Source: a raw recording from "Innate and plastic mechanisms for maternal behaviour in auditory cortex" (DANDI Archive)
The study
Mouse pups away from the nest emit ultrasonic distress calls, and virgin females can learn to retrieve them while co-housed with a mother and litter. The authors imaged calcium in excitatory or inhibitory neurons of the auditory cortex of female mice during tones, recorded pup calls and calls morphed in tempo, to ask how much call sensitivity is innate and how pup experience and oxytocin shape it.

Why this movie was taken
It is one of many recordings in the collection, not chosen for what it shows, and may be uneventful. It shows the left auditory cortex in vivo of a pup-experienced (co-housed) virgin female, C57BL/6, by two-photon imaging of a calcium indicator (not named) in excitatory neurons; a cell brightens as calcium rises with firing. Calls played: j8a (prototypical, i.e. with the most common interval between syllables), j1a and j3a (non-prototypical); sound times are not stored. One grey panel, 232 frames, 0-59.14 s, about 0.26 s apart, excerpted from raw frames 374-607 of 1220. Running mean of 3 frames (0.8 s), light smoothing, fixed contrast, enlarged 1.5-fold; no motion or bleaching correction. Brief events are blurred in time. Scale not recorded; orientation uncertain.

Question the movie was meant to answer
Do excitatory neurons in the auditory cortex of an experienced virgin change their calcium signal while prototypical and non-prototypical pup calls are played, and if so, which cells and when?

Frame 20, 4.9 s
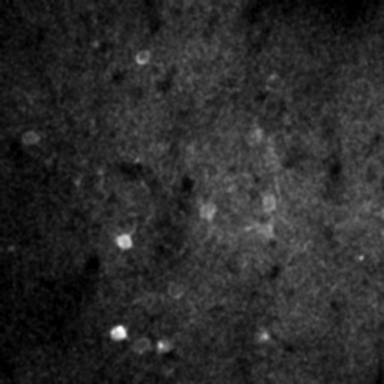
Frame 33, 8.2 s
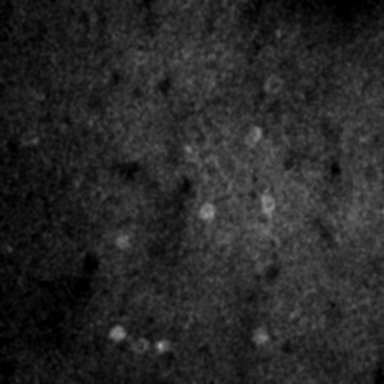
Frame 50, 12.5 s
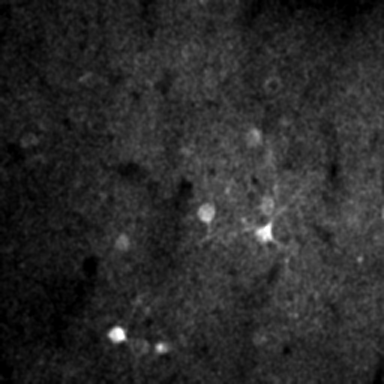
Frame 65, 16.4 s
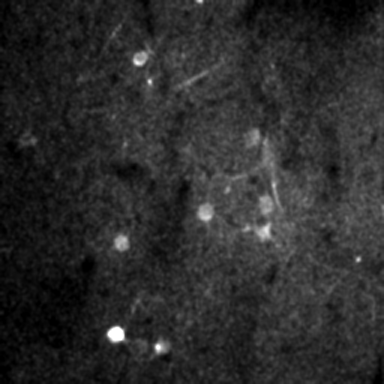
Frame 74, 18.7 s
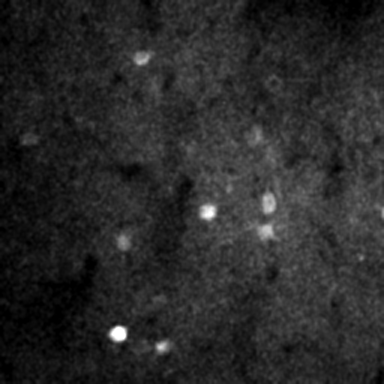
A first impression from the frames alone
The recurring pair may be part of a scattered ensemble of at least four members. Seen: the gap-side and ring-shaped neurons rise together near 5.5, 15-17, 31, 34, 38.8, 55 and 58.4 s. The soma beyond the small neighbour is also lit near 5-7, 31-35, 38.5 and 54 s and faintly at 58.4 s. The vessel-side fragments flash near 5.4, 33.8 and 38.5 s. The members are widely separated with quieter cells between them. The gap-side rise near 50.5 s leaves the ring silent, so membership is not fixed. Inference: partial, repeated co-recruitment of distant cells looks like a functional ensemble. A recurring small tilt of the plane is the main rival, because the ring is often lost between events.

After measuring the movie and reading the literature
Scattered auditory neurons sometimes light up together
In the hearing cortex of one female mouse, three scattered nerve cells and some nerve-fibre fragments lit up together more often than chance in three recordings, although all of them joined in only 4 of 13 events of the lead cell in the main movie and the lead cell was only loosely tied in the third recording.

Two tests the claim needs cannot be run: alignment to sound times, and to behaviour or depth. One that was run came out against it: in rec_15980588 gap-cell events recruit the others no more than chance (2 of 6 with at least two partners, p=0.99). The claim is narrowed accordingly.

What is seen. The gap-side cell, ring cell, lower soma and vessel-side fragments do rise together at about the listed times. Of 13 gap events in the main movie, 7 include at least two others (null 4.1, p=0.037) and 4 include all three (null 0.8, p<0.001); three have no partner. Having at least one partner is no more common than chance. Mean correlation is 0.48 (p=0.0002).

Two other recordings of the field were opened. In rec_15980583 the correlation is 0.59, and 6 of 9 gap events include at least two others (p=0.029). In rec_15980588 it is 0.49, carried mainly by ring, fragments and lower soma (0.53-0.63), with the gap cell weakly attached (0.35-0.45) and uncoupled in the first half. So correlation recurs in 2 of 2, gap-led recruitment in 1 of 2.

Could the picture produce it? The three-frame mean blurs events but does not synchronise cells; thinning frames changes nothing. The 59 s excerpt limits event numbers. No projection was used. A small focus or displacement share is real: event frames lie slightly displaced in the same direction and background contrast rises. Yet always-visible rings stay steady in the main movie (4-7% brighter in rec_15980583), the correlation survives displacement classes, and after removing shift, texture, background components and brightness 16 of 18 pairs remain significant. Focus alone is unlikely.

Is it sound? Field brightness follows a rhythm near 20 raw frames, perhaps the playback clock (inferred). The quartet as a unit does not, and shifts by whole cycles abolish co-firing. Shifts by three cycles do not separate observed from surrogate in rec_15980588. Responses to particular calls in irregular order, and movement or arousal, remain open.

The cause is untested. 'At least four members' means three somata plus neurite fragments whose parent cell is unknown; no connection or link with maternal experience is shown. The nearest opened paper, PMC9534770, already shows recurring ongoing assemblies in mouse auditory cortex; PMC8376248 shows loose, lasting ensembles in visual cortex. What is new is one instance, in one mouse and one field. The source paper could not be opened.

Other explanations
1. Tilt, focus or displacement, about 15% as main cause. For: quartet frames are displaced in the same direction in all three (main y -0.53 against 0.48 px, x 0.89 against -0.58); texture similarity is higher in events by about 0.9 and 1.1 SD in main and rec_15980583; the always-visible rings are 4-7% brighter in rec_15980583 (189/176, 192/184). Background contrast rises beyond its null in all three (0.19, 0.17, 0.27), and one motion-gradient term is just outside its null in rec_15980583. Background component 1 correlates with members up to 0.76, and removing three components cuts main gap-ring from 0.73 to 0.48. Against: rings unchanged in main (310/315, 229/228); within-displacement correlation persists (gap-ring 0.69, 0.68, 0.38); high-passed quartet nearly unrelated to shift (|r|<=0.21). No axial measure exists, so not excluded as a contributor.
2. Shared response to calls, about 20%. Sound times absent, so the decisive test cannot be run. Field brightness has a rhythm near 20 raw frames at similar phase in the three recordings (3.4, 6.0, 5.0 frames), possibly the sound clock (inferred; weaker in rec_15980588, absent in rec_15980606). Quartet fold rank 24, 8 and 27 of 32; 20-frame shifts abolish co-firing (null 0.00-0.02, p=0.0008). For: ring and soma lock in rec_15980583 (0.14, 0.07). With 60-frame shifts, the null stays below observed in main and rec_15980583 (0.50 against at most 0.31; 0.55 against at most 0.28) but not in rec_15980588 (0.39 against 0.45) (27 arrangements each). Response to particular calls in irregular order remains possible.
3. Movement or arousal as common drive: untestable, no behaviour. Image speed unrelated (|r|<=0.17), displacement related.
4. Chance, about 5%: rejected for correlation in three recordings; not for gap-led events in rec_15980588.

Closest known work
Nearest: PMC9534770 (opened, passages): two-photon mouse auditory cortex, synchronous population events in silence and sound, recurring ongoing assemblies distinct from evoked ones when awake. Same: recurring scattered co-active groups. Differs: hundreds of neurons, known sound times, no pup calls or maternal experience. What is left as new is only the instance: this field, pup-call playback, an experienced virgin.
PMC8376248 (opened, passages): visual cortex ensembles found by circular-shift surrogates, lasting weeks, with stable and flexible members. Same test and loose membership; other area.
PMC8354639 (opened, passages): auditory cortex noise correlations, similar in spontaneous and driven conditions. Pairwise, tones and noise.
PMC10499203 (opened, passages): auditory ensembles encode locomotion speed; supports rival 3.
PMC10372447 (opened, passages): layer 5 clusters; general resemblance.
PMC8387235 (opened, passages): same group, photometry; mentions call-sensitive ensembles in passing.
PMC12685297, PMC6737089 (not opened; abstracts): co-tuned ensembles, avalanches in auditory cortex.

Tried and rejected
- First background components removed nearly all correlation (gap-ring -0.10). I judged them contaminated by light of active cells leaking through the filter (inference) and remade them with masked filtering; components may still carry neural signal as well as focus.
- Bottom soma at 162,347 as intended fourth member: rejected on timing; it goes with the mid cell (r 0.73).
- 20-frame lock of the quartet: not found; the same folding found it in field brightness (percentile 1.00, 1.00, 0.87).
- At least one partner per gap event: no excess in any of three movies (10 of 13, 8 of 9, 4 of 6; null 9.6, 6.9, 5.3).
- Averaging: taking every third (or fifth) frame leaves quartet r 0.48, 0.58, 0.49, no surrogate as high in 3000.
- Repeated frames: none (smallest difference 49.9, median 53.5).
- Correction to my first draft: distances between members are about 70-300 displayed pixels, and the trunk lies about 170 pixels from the gap cell.
- Cannot be run here: whole raw recordings, sound times, behaviour, axial stack. Not done: deconvolution, movies 15980617 and 15980557 (other mice).

